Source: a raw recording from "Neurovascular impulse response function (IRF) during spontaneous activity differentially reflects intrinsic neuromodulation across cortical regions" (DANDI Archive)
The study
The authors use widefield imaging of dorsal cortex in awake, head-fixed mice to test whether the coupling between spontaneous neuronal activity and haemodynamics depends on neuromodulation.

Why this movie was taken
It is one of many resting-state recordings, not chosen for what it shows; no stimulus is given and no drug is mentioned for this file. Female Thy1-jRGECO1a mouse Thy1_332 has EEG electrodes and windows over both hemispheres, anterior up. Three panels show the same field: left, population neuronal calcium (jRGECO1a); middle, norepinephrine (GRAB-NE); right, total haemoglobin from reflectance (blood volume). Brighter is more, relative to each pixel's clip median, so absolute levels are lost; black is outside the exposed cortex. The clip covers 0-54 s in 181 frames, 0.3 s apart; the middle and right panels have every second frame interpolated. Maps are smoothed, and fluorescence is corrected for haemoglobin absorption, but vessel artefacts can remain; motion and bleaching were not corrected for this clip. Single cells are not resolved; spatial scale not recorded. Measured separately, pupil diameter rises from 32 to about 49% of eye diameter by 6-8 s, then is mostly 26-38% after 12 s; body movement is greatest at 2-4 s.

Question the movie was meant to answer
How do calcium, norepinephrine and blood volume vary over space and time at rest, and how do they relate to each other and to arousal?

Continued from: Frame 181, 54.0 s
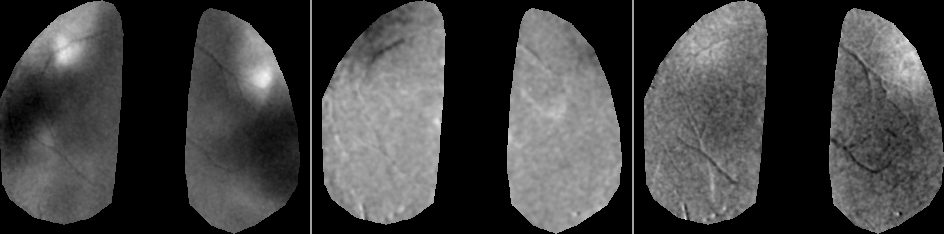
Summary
Awake cortex runs a fast neuronal network over a slower vascular one, with locus coeruleus norepinephrine able to influence both. Neuronal populations alternate between bursts and shared quiet within a few hundred milliseconds. Matching areas of the two hemispheres usually fire together (correlations 0.68-0.89), from medial cortex during movement (1.8-3.9 s) to repeated lateral bursts (43.2-44.4 s), though right lateral cortex fires almost alone at 18.6 s.

Blood volume has two parts. One shared cortex-wide swing makes up about four-fifths of its smoothed variance and follows calcium poorly (30.6, 33.9-36.0 s and later cycles). Once that is removed, all eight areas measured fill about 1.2 s after their own neurons fire (correlations 0.46-0.77). Medial cortex at 2.4-3.6 s, lateral cortex at 45.0 s and both anterior foci at 54.0 s show this directly; brief left lateral bursts at 36.9 and 40.8 s leave little filling.

Norepinephrine signal peaks at 5.4 and 7.2 s near the pupil's widest dilation, is low at about 25-31 s when the pupil is smallest, and is raised for most of 32-40 s as it re-dilates. Faster changes mostly mirror haemoglobin.

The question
Partly. Calcium is patchy, fast and often bilateral. Blood volume combines local neurovascular responses with global swings; in other mice such global swings track pupil diameter (PMC4922613), but here they do not do so clearly. Norepinephrine signal is mostly broad and opposes haemoglobin (correlation -0.69, no resolvable lag at 0.6 s sampling). In this mouse even local filling darkens it, along vessels and in tissue, so part of the opposition is probably uncorrected absorption. With the haemoglobin-linked part removed, its correlation with pupil in 2-s bins rises from 0.45 to about 0.7, so a slow arousal component, probably true norepinephrine, remains; much of that rests on the one movement episode. Whether norepinephrine changes coupling stays unresolved without manipulating it.

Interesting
1. Left blood volume changes less than right in every pair of areas measured: about 0.4-0.7 of the right per unit calcium in local responses, and 0.55-0.9 in shared swings. Norepinephrine signal opposes haemoglobin more steeply on the left. A haemoglobin map that underreports the left, so undercorrecting fluorescence, fits both; weaker left vascular reactivity would explain only the first. High confidence in the pattern, moderate in the cause. Test with matched whisker stimulation and laser speckle flow imaging on both sides.

2. Paired anterior foci fire while lateral cortex falls quiet at 26.4 and 54.0 s. Over the whole clip anterior and lateral activity on one side are only weakly correlated (0.15-0.26), so the two networks look more independent than competing. Moderate confidence. Test with longer recordings and callosal or thalamic silencing.

3. The strong opposition of norepinephrine and haemoglobin recurs in this mouse's other recording, but is weaker in three other mice with the working sensor and nearly absent in one with the ligand-insensitive sensor, where blood swings are larger. Such opposition is not automatic for this kind of correction, but it may belong to this preparation rather than to norepinephrine. Low confidence that it is mainly constriction. Test with the ligand-insensitive sensor in the same preparation, respiration and blood-pressure recording, and adrenergic blockade.

